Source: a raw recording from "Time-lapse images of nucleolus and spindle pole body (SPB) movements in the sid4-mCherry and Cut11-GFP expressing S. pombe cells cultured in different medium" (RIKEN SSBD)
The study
Live fission yeast (Schizosaccharomyces pombe) grown in five media (YEA with 3% glucose, taken here as the reference; YEA with 0.04% glucose; YEA with 3% glucose and NH4Cl; EMM; EMMG) were filmed to ask how nutrients affect movements in the nucleus. Each medium was imaged on a single day.

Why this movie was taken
It is one of several fields of cells in EMM minimal medium (standard recipe: ammonium as nitrogen source), and was not chosen for any event. Green: Cut11-GFP, nuclear envelope. Magenta, taken about 5 s after green: a red marker of uncertain identity. The archive lists Sid4-mCherry (spindle pole body) but names the dataset "nucleolus"; the labelled body is about 1 µm wide, so probably nucleolar (inference). Overlap is white. Cell bodies show only as faint background. Single panel, 512 x 512 px, 0.16 µm per pixel; 60 frames, 30 s apart, 0.5 to 30.0 min after acquisition began. Seven wholly black frames are missing files, not events. Each frame is a maximum projection of 41 planes 0.2 µm apart, lightly smoothed, so depth is lost and envelopes can look like mottled discs. Contrast is fixed; bleaching and drift are uncorrected. No stimulus is recorded; temperature and time in medium are unknown.

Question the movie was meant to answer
How, if at all, do the nucleus and the red-marked body move or change shape over 30 min in EMM?

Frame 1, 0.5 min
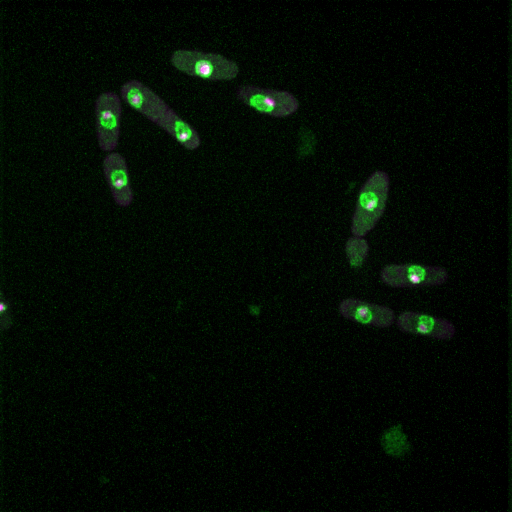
These fission yeast cells are mostly in interphase, each holding one round, closed nucleus about 2.5-3.3 µm across. Cut11, a transmembrane nucleoporin, outlines the envelope as a ring or mottled disc. The red-marked body is probably the nucleolus, where ribosomal RNA is made; its width of roughly 1.2 µm is too large for a typical spindle pole body. In most nuclei it sits to one side, as expected for a nucleolus resting against the envelope.

From other work, interphase microtubule bundles attached to the envelope push against the cell tips, keeping the nucleus near mid-cell while jostling and deforming it [PMC6829894]. Nutrients set growth and ribosome production, so they could alter both nucleolus and nuclear movement. This EMM recording supplies one condition for that comparison.

Three cells depart from the simple picture. One long, faintly waisted body carries a nucleus toward each end, and a thin dark line crosses the cytoplasmic background at the waist: a complete or nearly complete septum, so these are two daughters not yet parted. Another cell adjoins a small rounded body with no visible nucleus. In a third, the nucleus is stretched along the cell axis and the red body sticks out of the Cut11 signal at one end; this may be a real bulge, a pore-poor patch of envelope, or movement during the 5 s between channels. No spindle or dividing nucleus is evident.

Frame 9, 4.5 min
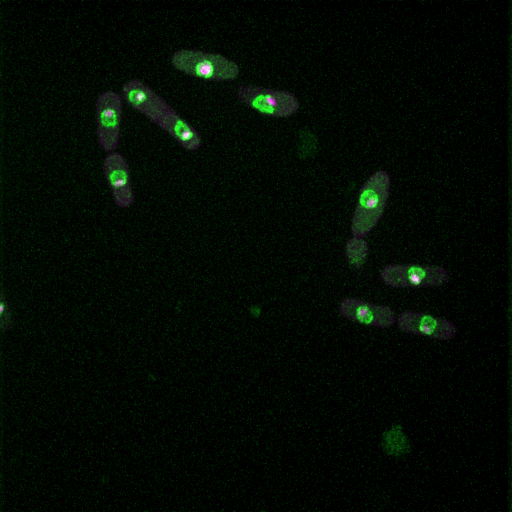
The interphase nuclei are held near their starting positions while their envelopes keep flexing. Over four minutes Cut11 outlines change from frame to frame between round, oval and slightly angular, but no nucleus travels far. This fits balanced microtubule pushing on a flexible envelope, though microtubules are unlabelled and projection also alters outlines.

Most red bodies keep their side of the nucleus, which suits a nucleolus anchored through rDNA at the envelope. The upper daughter of the septated pair differs: its red body begins near the middle of the nucleus, slightly toward the septum, and drifts to the flank by about 4 min. That nucleus may be starting to turn, partly in depth.

In the stretched nucleus, the red body stays at the same end, partly beyond the main Cut11 signal, in every frame. This persistence makes movement during the 5 s channel delay a poor explanation. Nuclear pores are known to be sparser over the fission yeast nucleolus [PMC8967992], so a Cut11-poor patch of envelope probably covers the body, which also favours its nucleolar identity. The septated daughters have not visibly separated.

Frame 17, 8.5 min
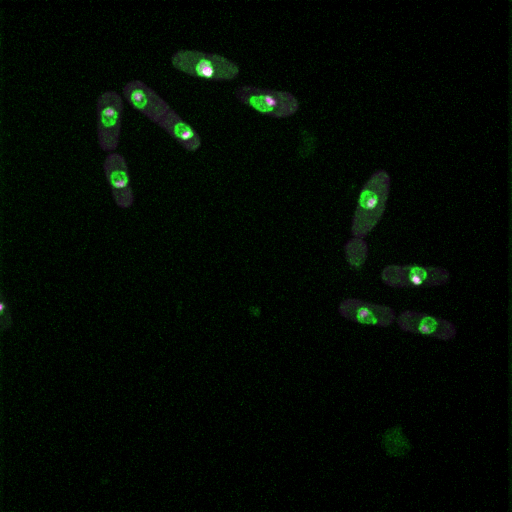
One nucleus is probably turning inside its cell, while others are only dented and released. In the upper daughter of the septated pair, the red body moves from the flank of the nucleus to its outer, tip-facing side by 8.0-8.5 min. If the body is a tethered nucleolus, the nucleus has swung round with it, or tilted in depth; microtubules acting on the opposite side could do this, but they are unlabelled.

The two daughter nuclei also draw slightly together: each edges about 0.2 µm inward from its outer tip, and the distance between them falls from 9.2 to about 8.9 µm. Daughter nuclei are known to recentre after division, so this direction is worth following.

Elsewhere the Cut11 outline deforms briefly and recovers. In the single cell above the lower end-to-end pair, the envelope draws out a short point at 6.5 min and is nearly round again by 8.5 min, and one nucleus of that lower pair now tapers toward its neighbour. Such one-sided points suit force at a small patch of envelope, probably from microtubules. The stretched nucleus still carries its red body at the same end, beyond most of the Cut11.

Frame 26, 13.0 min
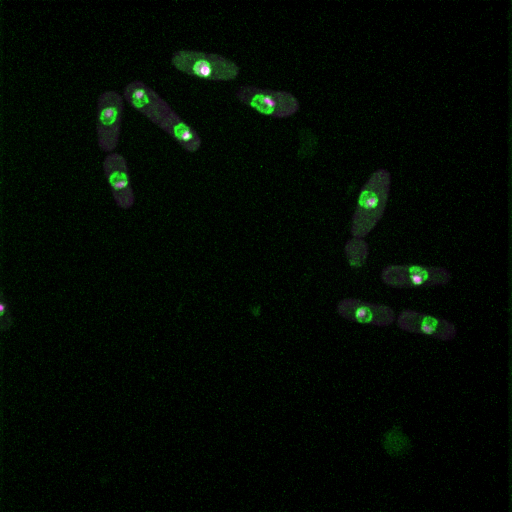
Most interphase nuclei keep their positions while their envelopes yield and recover. In the lower end-to-end pair, the nucleus that tapered toward its neighbour is round again by about 10.5 min and, after a smaller point at 12 min, at 13 min too, as expected if local pushes or pulls are released and envelope tension restores the shape.

The stretched nucleus changes most. Its Cut11-marked envelope extends alongside the red body at 10.5-11 min, then shortens into a compact, angular oval that flanks the body more closely. The red body stays on the same side but protrudes less, its centre now about 1.0 rather than 1.3 µm from that of the Cut11 outline, so this is a deformable nucleus, perhaps partly tilting in depth, which projection would hide.

In the septated pair, the upper nucleus becomes more angular and settles with its red body against the envelope on the outer side, completing its turn. Both daughter nuclei hold their small inward shift. In the cell beside the small nucleus-free body, the red body also begins to creep round the nucleus, away from the side facing that body. Most other red bodies keep their sides.

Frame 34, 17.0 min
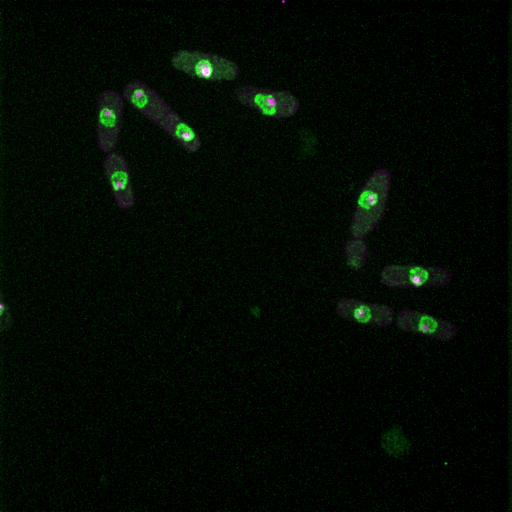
The large stretched nucleus is being remodelled within minutes. At 15 min its Cut11-marked envelope draws out to a blunt point on the side away from the red body. By 16.5 min that point has retracted, and the nucleus is shorter, with a lobe beside the body that persists at 17 min. The taper forming and relaxing this fast fits a transient push or pull on a soft envelope, probably by microtubules, though tilting in depth could contribute. The red body keeps its side throughout.

The nucleus beside the small nucleus-free body is instead turning while staying nearly round and in place. Its red body slides along the envelope by roughly 30-40°, from the side facing that body to the flank of the cell. A tethered nucleolus would be carried like this by slow rotation of the whole nucleus, probably under unequal microtubule forces; neither is labelled.

In the lower cell of the left end-to-end pair, the nucleus lengthens from round to oval along the cell axis after 15 min, with its red body still at the outer end. The septated pair has neither separated nor brought its nuclei closer together.

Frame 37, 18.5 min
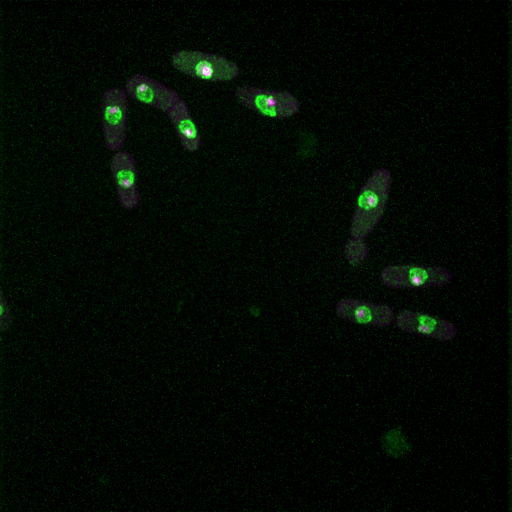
The septated cell is starting to separate into its daughters. It stays straight until 18.0 min, then within 30 s bends by roughly 40° at its septum, leaving two stiff halves, each with one nucleus, and the dark line between them deepens into a notch. In fission yeast, glucanases are known to digest the septum and surrounding wall, and turgor then splits the weakened joint abruptly, often on one side first so that the other acts as a hinge. The enzymes are unlabelled, but the suddenness and the bend exactly at the septum fit that process. The halves still touch, so separation is not shown to be complete.

The left end-to-end pair shifts by about 1 µm in the same 30 s while other cells stay put, so it was probably dragged by contact. The nuclei's displacement here is therefore mostly whole-cell motion, with the red bodies still at their outward sides.

The lower nucleus of that left pair has meanwhile rounded up again, so its elongation was transient.

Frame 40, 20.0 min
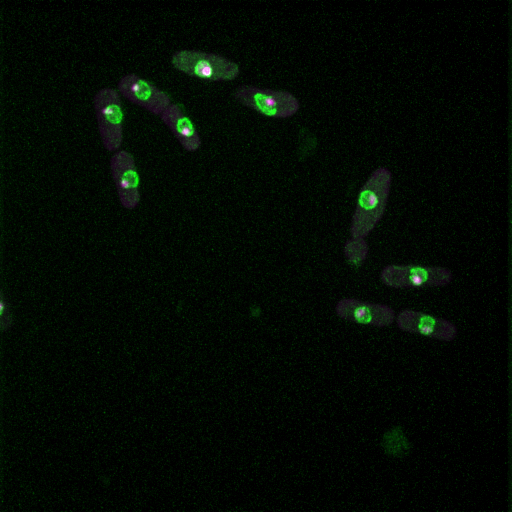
The two daughters are still releasing strain at their joint, probably as more of the wall between them gives way. They stay bent by about 44° at 19.0 min, then make another abrupt movement that halves the bend to about 22° by 20.0 min. The upper daughter swings outward, while the lower daughter's far tip hardly moves, as if held in place. A second rupture on the hinge side would explain this. A dark cleft now divides the daughters, but a remaining bridge of wall cannot be excluded.

At 20.0 min, the red body seems to jump out of the envelope in the upper daughter and in both cells of the adjacent left pair. The faint cell bodies are offset the same way, by about 1 µm, so these cells moved during the 5 s between channels; their nucleoli did not exit. The left pair was probably moved by contact again, this time back toward where it started, after its lower cell had slid a further 0.7 µm by 19.0 min.

Elsewhere, nuclei remain centred. The stretched nucleus stays elongated, with its red body nestled against the same side.

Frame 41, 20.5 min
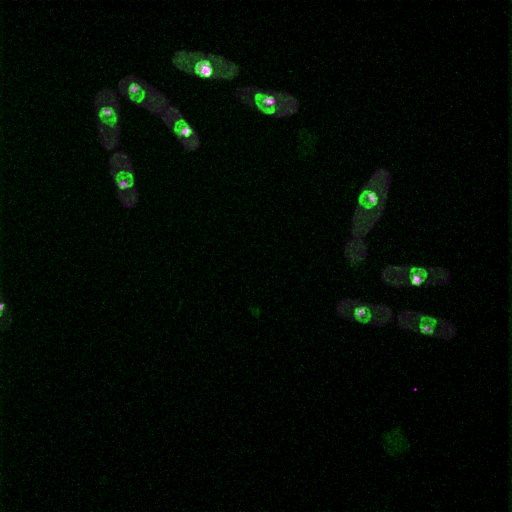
The daughters have settled after their second abrupt movement, and their nuclei are intact. Their red bodies lie almost where they did at 20.0 min, while the Cut11 envelopes of the upper daughter and both cells of the left pair have caught up by about 1 µm, enclosing or overlapping the red bodies again. This supports the earlier reading: most of the displacement fell within the roughly 5 s between channels, too fast for growth and in keeping with sudden release of stored wall strain.

The lower daughter's nucleus moved only about half as far, as expected if that cell pivoted near its outer tip. The daughters remain bent and in apparent contact, but their inner ends, flat against the septum before the split, now look rounded, as if turgor has pushed each exposed septal wall outward into a new cell end.

The upper nucleus of the left pair now looks more angular, perhaps from the jolt or ordinary microtubule pushing. The stretched nucleus is slightly more compact, with its red body still on the same side.

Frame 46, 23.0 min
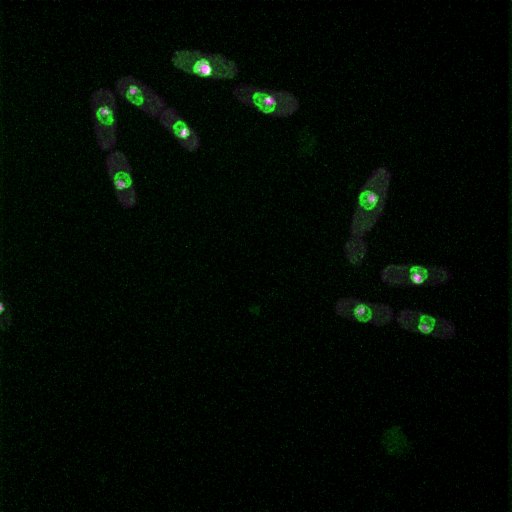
With the jolt over, the nuclei are back to local deformation inside cells that stay nearly still. The clearest case is the lower cell of the left end-to-end pair. At 21.5 min its Cut11 envelope draws out a small beak at the tip-facing corner of the nucleus, beside the red body. The beak has largely retracted by 22.0 min, leaving an angular edge, and the outline is nearly round by 23.0 min. A point this narrow and brief suggests force on a small patch of envelope, probably from a microtubule bundle, followed by recoil under envelope tension. The red body stays on its own side, so the pull does not turn the nucleus.

The daughters make no further abrupt movement and keep their bend, so the stored wall strain is probably largely spent; they still appear to touch. The upper daughter's red body remains at the outer end of an oval nucleus.

The stretched nucleus remains elongated, but by 23.0 min its Cut11 outline is smoother and surrounds more of the red body, again fitting reshaping or tilt rather than a fixed bulge.

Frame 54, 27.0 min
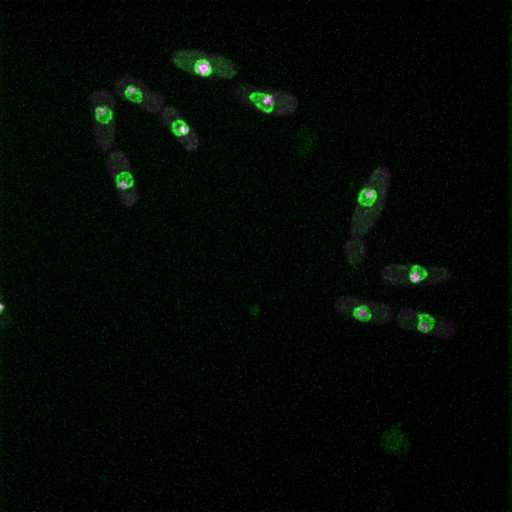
The stretched nucleus goes through another round of reshaping while its cell stays still, so this force or tilt is acting on the nucleus rather than on the cell. At 23.5-24.5 min its Cut11 envelope becomes shorter, broader and lobed on the side across from the red body. By 25.0 min it is lengthening again, and by 27.0 min it is a smoother, elongated wedge. The red body stays on its usual flank throughout. Repeated reversal without net travel fits changing microtubule forces on a pliable envelope, probably with surplus membrane, rather than steady growth or the onset of mitosis; no spindle or paired nuclei appear.

The nucleus beside the small nucleus-free body keeps turning without changing shape: its red body, which was at the cell's flank, now lies on the side toward the far tip. In the lower cell of the left pair, the red body shifts slightly from one corner of the nucleus toward the middle of its outer end, at most a small turn or tilt. The daughters keep their bend and make no new jump, which strengthens the view that their stored strain is largely spent. Their nuclei now sit a little further from the outer tips than before the split.

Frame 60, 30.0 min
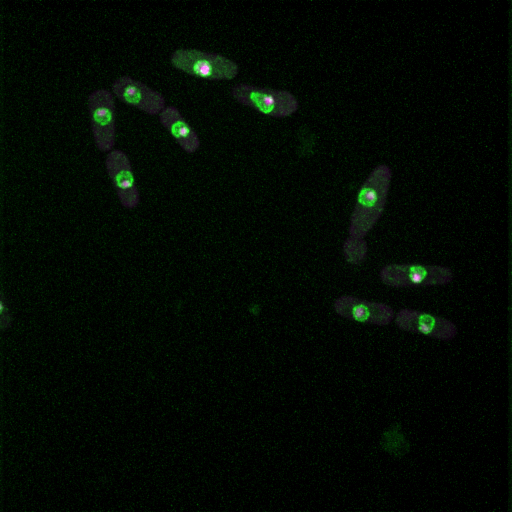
The upper daughter's envelope is briefly drawn toward its sister and then recoils, so the nucleus is still under local force now that the cell has stopped jumping. Its Cut11 outline, already oval, sharpens to a point on the joint-facing side at 27.5 min, is compact by 29.0 min and is almost round by 30.0 min. The red body stays at the outer end. A microtubule push or pull on one patch of envelope, then tension-driven recovery, is the likely cause. The tug brings no further shift, but since the first frame both daughter nuclei have moved about 0.8 µm inward from their outer tips; the lower one is now at its cell's centre, so slow recentring is supported.

The stretched nucleus becomes lobed around its red body at 29.0 min and is a tapered wedge again by 30.0 min, so it fluctuates between shapes rather than progressing toward division.

Over 30 min in this EMM field, most interphase nuclei flex in place with their red bodies on one side, as expected for tethered nucleoli. Two nuclei turned: the upper daughter's early on, and the one beside the nucleus-free body, by about 90° over some 20 min. The largest displacements came from daughter-cell separation. Whether EMM alters these movements requires the other media.

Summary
Interphase fission yeast hold one closed nucleus near mid-cell. From other work, microtubule bundles attached to the envelope push against the cell tips, and the tethered envelope recovers elastically [PMC6829894]; microtubules are unlabelled here. The Cut11-marked envelopes repeatedly deformed and recovered: a brief point at 6.5 min, a beak at 21.5 min that was gone by 23.0 min, and a point in the upper daughter at 27.5 min that had rounded by 30.0 min. The large stretched nucleus cycled between wedge and lobed shapes throughout without entering mitosis. The red-marked body, probably the nucleolus, kept its side in most nuclei, as if tethered, but two nuclei turned. In the upper daughter it moved from near the middle to the outer side by about 8.5 min. In the cell beside the small nucleus-free body it travelled about 90° round a nearly circular nucleus, mostly between 10 and 27 min.

The biggest displacements were mechanical. Two daughters, divided by a visible septum from the first frame, bent abruptly by about 40° at 18.5 min and straightened to about 22° at 20.0 min, probably as turgor broke the weakened wall; the neighbouring pair shifted with them. A dark cleft and rounded inner ends followed. Both daughter nuclei moved about 0.8 µm inward from their outer tips over the movie. Several cells also elongated by roughly 0.4-0.7 µm.

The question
The movie answers this partly. Nuclei flex over about 0.5-2 min and mostly travel less than 1 µm within their cells, a few drifting slowly with growth or recentring. Most do not turn, but two of ten did, so slow rotation is part of the behaviour (compare 0.5, 13.0 and 30.0 min). Jumps at 18.5 and 20.0 min are whole-cell movements, and the apparent separation of envelope and red body at 20.0 min comes from the delay between channels. The red body keeps roughly its size; its finer shape is unresolved. Projection hides tilt, the marker's identity is uncertain, and one field cannot show whether EMM matters; a turn of similar size occurs in a rich-medium field, so rotation is not peculiar to EMM.

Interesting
1. Nuclei may track one-ended growth. In the left cell of the lower pair, the tip away from its neighbour advances about 0.7 µm and the nucleus about 0.4 µm, staying at the same fraction of cell length; the whole cell slides by about 0.2 µm, so part of this is not growth. An out-of-focus cell moved only about 0.1 µm, which argues against field-wide drift. Microtubule centring could do this, but so could a microtubule-independent pull toward growing tips [PMC8015250]. Moderately sure. Test: mark the cell wall, track both tips and the nucleus, and compare MBC with loss of actin cables.

2. Daughter separation comes in two jolts about 1.5 min apart, perhaps from rupture on one side and then the other. Sure of the jolts, less of the cause. Test: fast imaging with a septum stain, glucanase mutants (*eng1*, *agn1*) and lowered turgor.

3. The stretched nucleus shows little Cut11 around part of its red body. Nuclear pores are sparser over the fission yeast nucleolus [PMC8967992], which would explain this and supports a nucleolar marker; tilt may add to it. Moderate confidence. Why this nucleus stays stretched is open; surplus membrane is one guess. Test: three-dimensional imaging with a general envelope marker and a confirmed nucleolar marker.

4. Some nuclei rotate by about 90° within half an hour while neighbours hold their orientation. Fairly sure of the turn, not of its axis or motor. Test: follow the spindle pole body and nucleolus together in three dimensions, with and without MBC.

